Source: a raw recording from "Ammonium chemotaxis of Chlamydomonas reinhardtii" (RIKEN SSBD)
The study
Petri dish assays of ammonium chemotaxis in this green alga. Cells in ammonium-free liquid about 2 mm deep (10^6 cells/ml in the published protocol, even white light) lie between two 20 mm agarose blocks, one with 21 mM NH4Cl and one with none, so a gradient develops by diffusion over 24 h. Wild-type strains, motility, phototaxis and ammonium-transport mutants and AGG1 transgenic lines were photographed.

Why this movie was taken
It is one of three listed pf18 recordings, in a set comparing strains. pf18 (CC-1036) has paralysed cilia; it can glide but not swim. Left dish: blocks at left and right, ammonium block not marked. Right dish: no blocks, a phototaxis assay under one-sided light (inferred from file names; direction unknown). Colour photos from above; green is the algae's own pigment and reflects local cell density, whether from movement or growth. Single cells are not resolved. Frames 1, 2, 3, 5 and 9 are at 0.0 (setup, blocks added), 2.3, 5.5, 11.6 and 25.4 h; the others are black. About 240 µm/pixel (estimated). Dishes were cropped, centred and rescaled; small shifts remain, and exposure, tint and glare vary.

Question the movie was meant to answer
Does the distribution of pf18 cells change around either block over about a day, and if so when and where?

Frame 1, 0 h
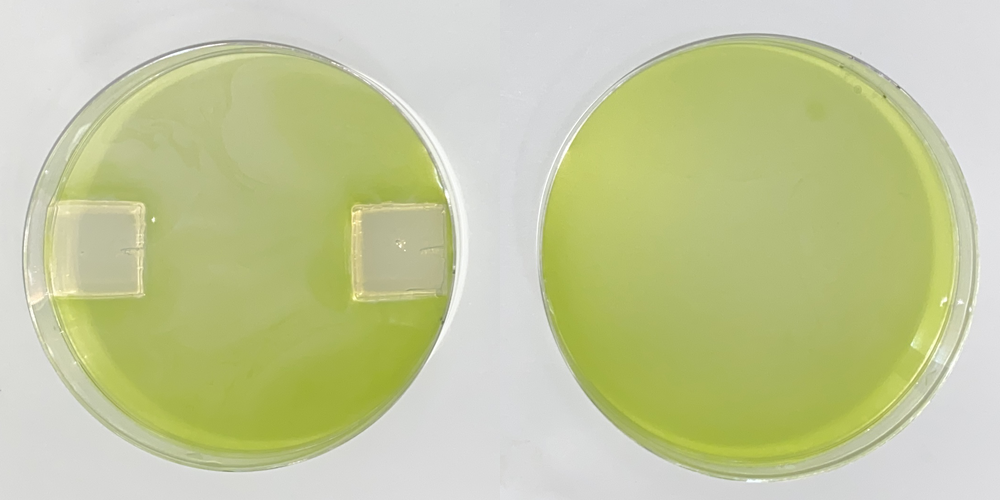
Each dish holds a shallow suspension of *Chlamydomonas*, single-celled algae whose chlorophyll makes local cell density visible. Wild-type cells swim by beating two cilia in a breaststroke and can bias that swimming toward ammonium, a preferred nitrogen source, or in response to light. From other work, pf18 cilia lack the central pair of microtubules and are paralysed, although intraflagellar transport motors can still drag the cells along a surface at about a micrometre per second, often reversing. The experiment therefore asks whether pf18 cells can redistribute as ammonium diffuses from one block, or whether doing so needs beating cilia.

At setup the population is already uneven. Cells are dense along the lower rim and around the right block, with a crescent on its inward face, while paler, swirled streaks cross the middle of the dish. Ammonium has had almost no time to diffuse, so this cannot be chemotaxis; pouring and inserting the blocks probably displaced the suspension, and cells that cannot swim would be slow to even it out. The crescent does not identify the ammonium block, and later accumulation must exceed it. The block-free dish lacks such swirls, showing only smooth shading that could be partly illumination, so no light response can be inferred yet.

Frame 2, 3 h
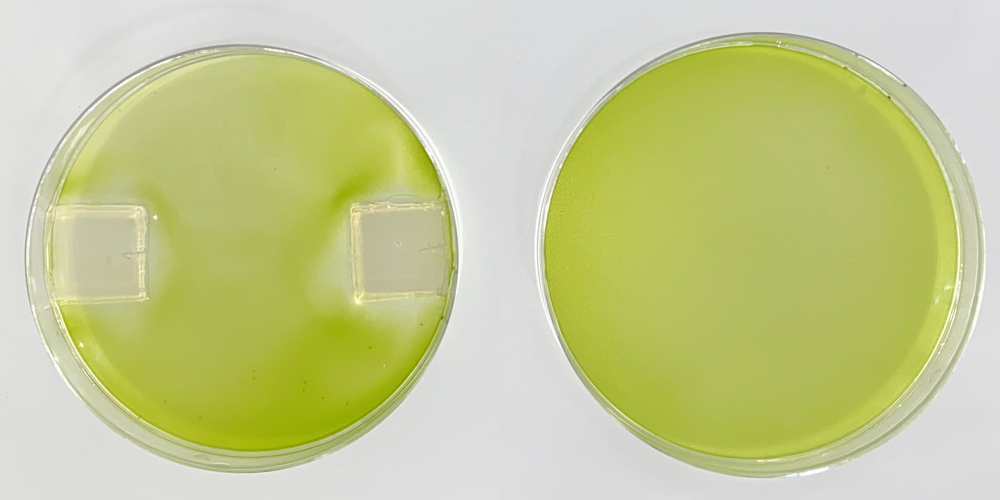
The pf18 cells have been displaced away from the blocks, the opposite of gathering at ammonium. Both blocks now have cell-poor margins, broader around the right one, where the setup crescent has given way to a pale zone bordered by denser cells, especially off its inner corners. Because both blocks are cleared, ammonium-specific repulsion is not needed to explain this, although the asymmetry could reflect the ammonium block or the uneven start.

The widest clearing is several millimetres to about a centimetre. Gliding at a micrometre per second would need almost unbroken outward travel to achieve that, so passive transport is more likely: settling cells were probably carried by weak currents along the bottom, driven by density differences between block and medium. The swirls have also blurred, so the earlier expectation of slow evening-out was too strong. Without blocks, no such clearings formed; the side nearer the other dish looks denser and slightly grainy, perhaps from settling, but changed lighting prevents a phototaxis claim.

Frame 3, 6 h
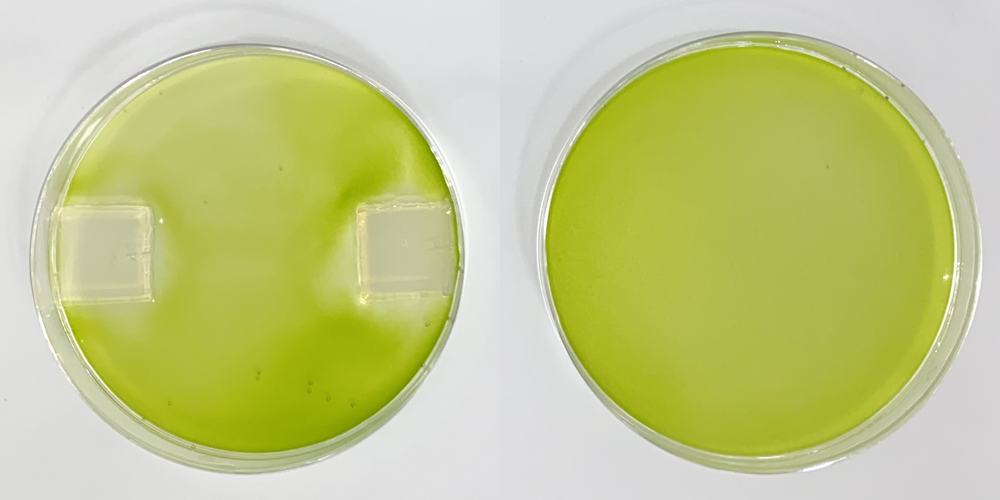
The pf18 cells around the right block have begun to green ahead of the rest, although the population has largely stopped redistributing. The clearings, the dense patches off the right block's inner corners and the narrow pale streak beside it keep nearly the same places and shapes as at 3 h. The patch off the upper inner corner absorbs about a third more light, while the matching area near the left block gains little or nothing. The block-free dish deepens evenly, at least partly because its surroundings are dimmer, and shows no such one-sided gain. Local chlorophyll synthesis or early growth on ammonium leaking from the right block is a plausible cause; slow gathering of nearby cells could add to it.

Most displacement happened early, as expected if currents after block insertion weakened and the cells settled on the bottom, although settling is not directly visible. Simple diffusion would carry ammonium roughly a centimetre by now, so many cells near its source have probably been exposed to it, yet they gather at neither block. Steady gliding could cover about a centimetre in this interval. Instead the clearings remain, at most slightly narrower at the right block, so any gliding produces little net travel, probably because cells pause and reverse. Without blocks, the cells show no clear new light-directed accumulation.

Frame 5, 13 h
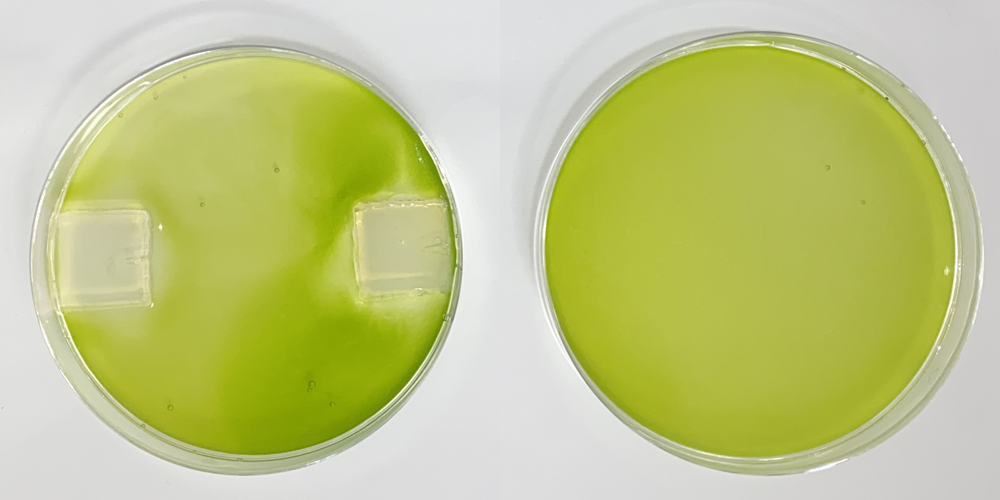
The pf18 cells on the right side of the block dish have become much greener than those on the left, while cells in the block-free dish have barely changed, so exposure cannot explain it. The greening region absorbs roughly 40% more red light than at 6 h. Cells elsewhere have hardly thinned, although supplying that gain by migration should have cost them roughly a fifth of their density. Most of the gain is therefore probably made locally, by division or more chlorophyll per cell, and the right block is probably the ammonium source.

The cells themselves show little sign of travel: the pale streak beside the right block and the dense patches off its corners survive and deepen in place, and the block's margin stays cell-poor, though narrower and greener at its edges. A swimming population drawn to the block would be expected to fill that margin.

Half a day of diffusion would spread most ammonium about 1–2 cm, but the greening reaches 3–4 cm from the block along the lower side, where cells were already dense. Its edge lies only a few millimetres beyond the edge of that dense area at 6 h. Currents may have carried ammonium and cells there together, or traces of ammonium may be enough. Some drift or gliding over short distances cannot be excluded.

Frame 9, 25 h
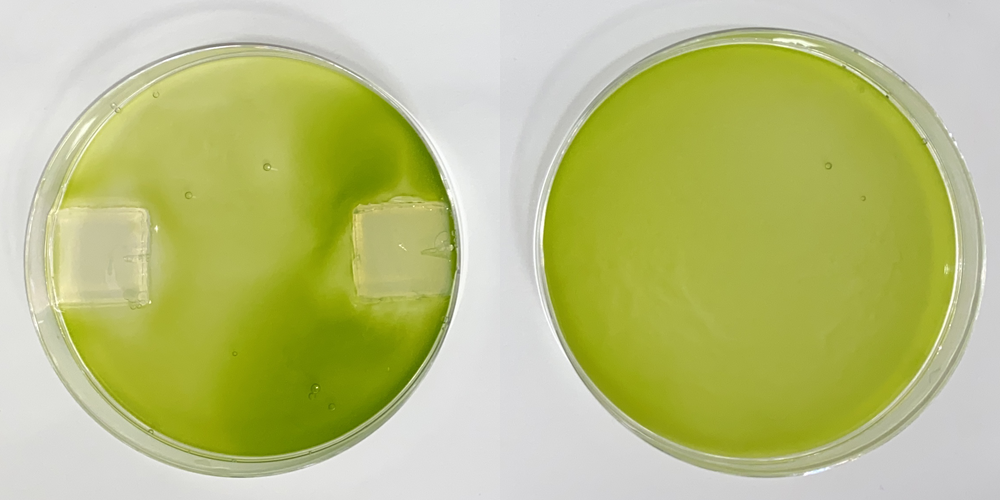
The pf18 cells keep greening roughly where they lie and still have not gathered at either block. The right-hand region gains about as much absorbance as it did between 6 and 13 h, but over twice the time, so the process has slowed rather than stopped. Cells in the block-free dish and on the left also darken a little while the background and the left agarose stay equally bright, so this is probably modest growth or pigment rather than exposure, and it is far less than the gain on the right.

Only the right block's margin fills: the cleared wedge facing inward and the strip below it become clearly greener and less sharp, yet remain paler than the cells beyond, while the clearing at the left block is unchanged. Local division, or slow gliding and drift over a few millimetres, could partly fill them. The right block itself takes on a green tint that the left one lacks, perhaps from cells growing on or under the agarose, or from light coloured by the dense cells around it.

Ammonium should by now have spread about 2–3 cm by simple diffusion, but the green boundary has moved no more than a millimetre or two. That weakens a simple link between greening and spreading ammonium: early transport, which set local cell density, probably shaped the pattern too, and uptake by the cells may hold the edge in place.

Over the day, then, pf18 cells were displaced early and then greened mainly on one side, without clear ammonium-directed accumulation. This is consistent with chemotaxis needing beating cilia, as in a separate lane assay where gliding pf18 did not show ammonium chemotaxis (PMC11621555). Without blocks, the cells show no clear light-directed shift.

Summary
*Chlamydomonas* normally reaches ammonium by swimming; pf18 cells have paralysed cilia, leaving gliding and passive transport. At setup (0 h) the cells are unevenly mixed, before ammonium could spread far. By 2.3 h (labelled 3 h) they have been displaced from both blocks, most broadly at the right one, probably as weak density-driven currents moved settling cells. At 5.5 h the clearings and dense patches hold nearly the same positions, so large-scale transport has mostly ended, but cells near the right block have begun to green ahead of the rest.

By 11.6 h (labelled 13 h) cells over much of the right half are much greener, whereas those in the block-free dish barely change from 5.5 h. The right block is therefore probably the ammonium source, with cells dividing or making chlorophyll. Through 25.4 h this region gains about as much again, at a slower rate, and its boundary hardly advances. The right block's cleared margin partly fills but stays paler than its surroundings; the left one does not fill. Without blocks, the cells show no clear shift toward or away from light.

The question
Yes, the distribution of green changes, but not as chemotaxis would predict. Both blocks acquire cell-poor margins by 2.3 h, largely retained at 5.5 h. The right half starts to become greener between 2.3 and 5.5 h, is much greener by 11.6 h and deepens further by 25.4 h. In no frame do pf18 cells clearly gather against either block, so the movie shows no clear ammonium chemotaxis. This fits a need for beating cilia, and a separate lane assay also found that pf18 did not perform ammonium chemotaxis (PMC11621555), but there is no wild-type dish here for comparison. Long-range movement is unlikely to supply most of the greening, because cells elsewhere do not thin to match. Division and pigment cannot be separated because single cells are unresolved, and the ammonium block is unmarked.

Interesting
1. By 2.3 h cells are cleared from both blocks, more at the right. Similar clearings form at both blocks in sister dishes of pf18 and of pf14, another mutant with paralysed cilia. Dense salt leaving an ammonium block could drive a bottom current, although the left clearing needs another cause. I am moderately confident in passive transport. Dye, fixed cells and blocks of matched density would test it.

2. The green region's lower edge moves outward only 3–5 mm between 5.5 and 11.6 h and then nearly stalls. Dilute ammonium could have diffused this far, so cells may have stopped its spread by taking it up, or early currents may have set the edge. By 25.4 h a strip just outside the upper boundary is paler than the cells on either side, hinting at local movement into the green region. My confidence is low. Mapping ammonium, cell counts and chlorophyll per cell across the edge, including in uptake mutants, would separate these.

3. Small round bodies appear in both dishes, and those that persist to 25.4 h have enlarged. They could be photosynthetic oxygen bubbles or lid condensation; my confidence is low. Lid-off close-ups and dark or DCMU-treated dishes would tell.

